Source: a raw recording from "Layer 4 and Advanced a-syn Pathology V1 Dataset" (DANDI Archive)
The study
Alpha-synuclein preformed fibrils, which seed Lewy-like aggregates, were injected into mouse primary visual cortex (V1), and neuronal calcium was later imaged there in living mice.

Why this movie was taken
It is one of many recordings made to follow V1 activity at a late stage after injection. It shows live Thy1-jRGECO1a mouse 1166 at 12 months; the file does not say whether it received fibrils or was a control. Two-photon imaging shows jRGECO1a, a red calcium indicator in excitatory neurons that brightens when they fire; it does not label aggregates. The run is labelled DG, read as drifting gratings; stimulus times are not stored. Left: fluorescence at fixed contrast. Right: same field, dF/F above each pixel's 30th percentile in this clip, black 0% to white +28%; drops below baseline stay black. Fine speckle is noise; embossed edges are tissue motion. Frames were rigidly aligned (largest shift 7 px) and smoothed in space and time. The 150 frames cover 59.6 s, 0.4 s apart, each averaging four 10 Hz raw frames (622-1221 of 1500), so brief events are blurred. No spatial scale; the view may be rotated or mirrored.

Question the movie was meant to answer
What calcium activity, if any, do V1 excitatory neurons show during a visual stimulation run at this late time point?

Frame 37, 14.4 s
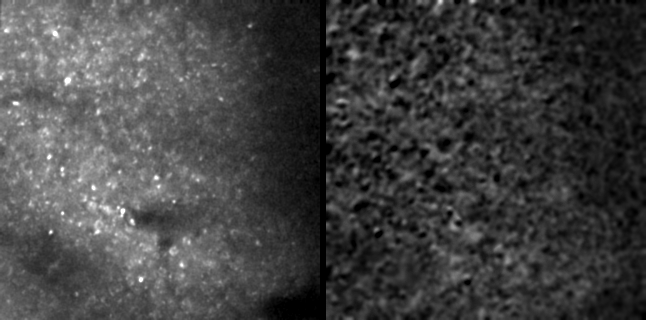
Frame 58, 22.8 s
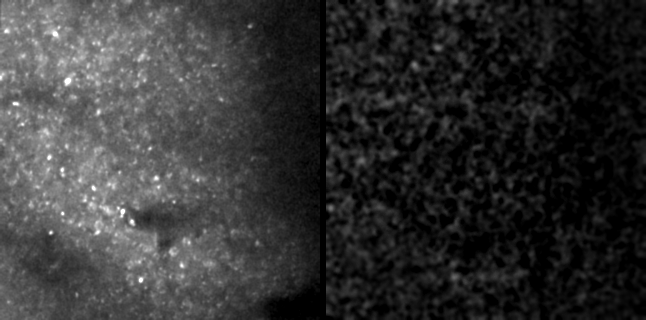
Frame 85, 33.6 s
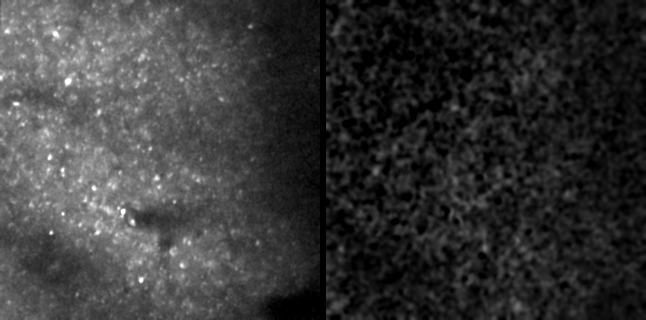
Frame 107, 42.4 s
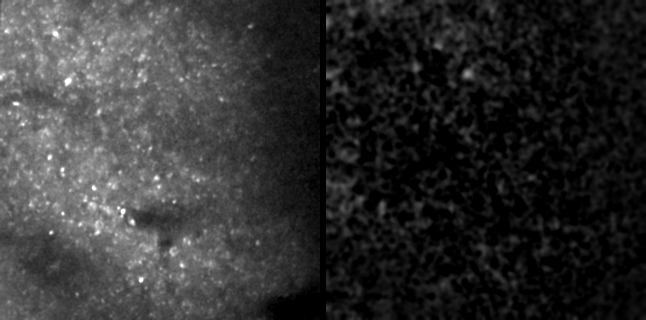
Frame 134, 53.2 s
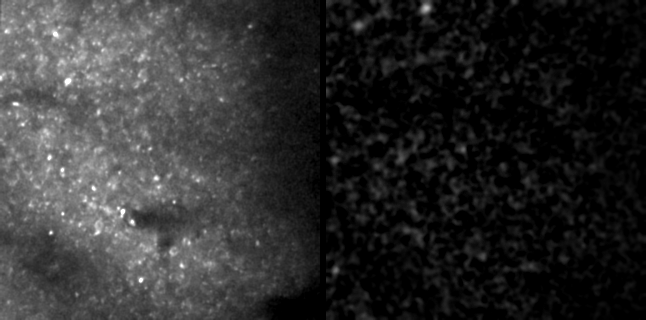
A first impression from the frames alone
One site brightens at 18.4, 30.4, 42.4 and 54.4 s, 12 s apart or every third neuropil cycle. Seen: the same compact upper site is raised at 18.4, 30.4, 42.4 and 54.4 s, with an extra event near 22.8 s that breaks the series. At 42.4 and 54.4 s the ring-like neuron is raised with it; the 54.4 s event is not in the notes. Inference: if the 4 s neuropil rhythm is a grating cycle, this cell may respond to one stimulus that returns every three cycles, or may skip cycles intrinsically. The notes said single-cell locking could not be shown, so this is a specific lead. Caution: only sampled frames are shown, the late events are weak, and four times from one site can line up by chance.

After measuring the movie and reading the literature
Visual-cortex spot flashes on some stimulus cycles
In an aged mouse, one small spot in visual cortex brightens in step with a 4-second rhythm that is probably the repeating visual stimulus, but on only about half of the cycles, and the claimed strict every-third-cycle (12 s) pattern does not hold up.

First, the missing test: stimulus times and grating order are not stored, so tuning cannot be tested, and only 60 s of the run is available. The test that could be run, for a third-cycle pattern, mostly came out against it.

The spot is real. A compact site in the upper field rises at 18.4, 30.4, 42.4 and 54.4 s, by about 9-19% over a local annulus. Movement, focus and whole-field brightness explain 3% of its trace.

The 12 s series is not. It takes in 4 of 7 detected peaks. The others, at 10.4, 22.4 and 34.8 s, sit between, and the 34.8 s event exceeds the one at 42.4 s. No event occurs near 6 s. Sampled frames hid 10.4 and 34.8 s. This matches the first reader's own refutation: events at arbitrary multiples of 4 s. A 12 s chain of four arises by chance in 13% of such sequences. The period tests are borderline, uncorrected and post hoc (p = 0.058; p = 0.015). The ring-like neuron does not share the series: its main events come at 2.4, 5.6 and 8.4 s, and 54.4 s is not a detected peak.

What holds is the 4 s lock. All 7 site peaks share one phase, and this survives changes of threshold at annulus gains near 1, though a gain of 2 alters the peak list and can leave too few peaks to test. Locked sites number 16, 20, 13 and 14 of 80 in the four DG movies, against 3 and 5 of 80 in two spontaneous movies, with 4 expected by chance. A stricter Rayleigh criterion found only 0-2 of 80 in any movie, so most locking is weak. The field rhythm has the same phase from run start in this mouse's two DG runs and is absent from its spontaneous run. It is weak in one of three other DG movies.

The cause is untested. By inference, a V1 cell or process responds to some grating presentations, through tuning or ordinary unreliability. Leftover neuropil at the site, and a minor light leak or stimulus-locked vasomotion (PMC11023696) in the field rhythm, are not fully excluded. In this mouse's other DG run, population responses repeat at eight cycles, which hints at an eight-step order, but in 1 of 4 DG movies only.

The nearest paper opened, PMC6181368, already describes tuned V1 grating responses with this indicator. No source paper was found, and injection status is unknown, so nothing can be attributed to synuclein. The finding as stated is mostly ordinary.

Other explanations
(a) One stimulus returning every third cycle (about 6%). For: four equally spaced events, lag-3 p=0.015 uncorrected; 12 s gave the most qualifying quadruples among six spacings. Against: only 4 of 7 peaks fit; no event near 6 s; population lag-3 z 0.9, ranging from -2.0 to 1.0 with site choice. The one strong population lag is 8 cycles, in this mouse's other DG run (z 2.9-4.2 over site sets, max-lag p<0.0005); 1 of 4 DG movies, from 6 trial pairs, and not significant here (z -0.2 to 1.9).
(b) Intrinsic skipping with a fixed 12 s rhythm (about 2%). Against: same facts; 20 of 135 frequencies tested exceed 12 s in the site's spectrum.
(c) Motion or focus (about 5%). For: embossing at 18.4 s; field sharpness falls as brightness rises (r = -0.39). Against: R2 of 0.03 at this site; shifts and sharpness carry little 0.25 Hz power in this movie (0.003, 0.001, 0.023); clean compact spot at 54.4 s. Out-of-plane motion was tested only through sharpness.
(d) Screen light leak into the field rhythm. Against as main cause: amplitude rises with baseline brightness, 11.5 to 32.9 units. The non-zero intercept leaves room for a minor leak; it would not produce a compact site.
(e) Stimulus-locked blood-volume change for the field rhythm: not excluded (PMC11023696); it does not readily explain a compact site that skips cycles.
(f) Neuropil left after subtraction (about 5%): not fully excluded, since results shift at gain 2, but large field cycles such as 46 s leave no event at the site.

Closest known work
NEAREST: PMC6181368 (opened, passages): Thy1-jRGECO1a mice, V1 layer 2/3, drifting gratings in 8 directions, tuned cells with single trials overlaid (Fig. 3 caption; figure not seen). Same indicator, area and kind of stimulus; differs in anaesthetised mice with known stimulus times and no fibril study. What is left as new is only that such responses are seen at 12 months in this dataset; no new response type.
PMC7092962 (opened, passages): about half of superficial mouse V1 neurons respond to drifting gratings.
PMC11023696 (opened, passages): 0.25 Hz oscillating stripes entrain 0.25 Hz vasomotion in mouse cortex; rival for the field rhythm.
PMC8643497 (opened, passages): striatal fibrils, somatosensory cortex, raised spontaneous and whisking activity; different area, no gratings.

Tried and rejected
NEEDED BUT NOT POSSIBLE: alignment to grating times and order (not stored), and the full 1500 raw frames (only 600, as averaged 8-bit frames).
CAME OUT AGAINST THE FINDING: fixed periods of 2-6 cycles for the site (best is period 3, p = 0.058); ring-like neuron period 3, R2 0.19, p = 0.29. Population lag-3 repetition: none in six movies, while the same test found lag 8 in rec_16238527, so it can detect repetition.
INCONCLUSIVE: trial-similarity match between the mouse's two DG runs, r = 0.23, p = 0.041, one of three run pairs. Spacing scan, 12 s at 0.15 quadruples per start frame against 0-0.07 for others, not separated from this site itself.
PROCESSING: averaging four 10 Hz frames plus 1-2-1 smoothing blurs time to about 0.4-0.8 s, so phases are coarse and brief events are weakened; it has no step at 4 or 12 s. Neither averaging nor excerpting explains a 4 s rhythm found in DG but not spontaneous runs processed the same way. Reading sampled frames did create the apparent 12 s series, because intermediate events at 10.4 and 34.8 s were not shown. The 30th-percentile baseline with falling brightness hides late events in the right panel; traces were detrended. Rigid alignment leaves embossing at 18.4 s.

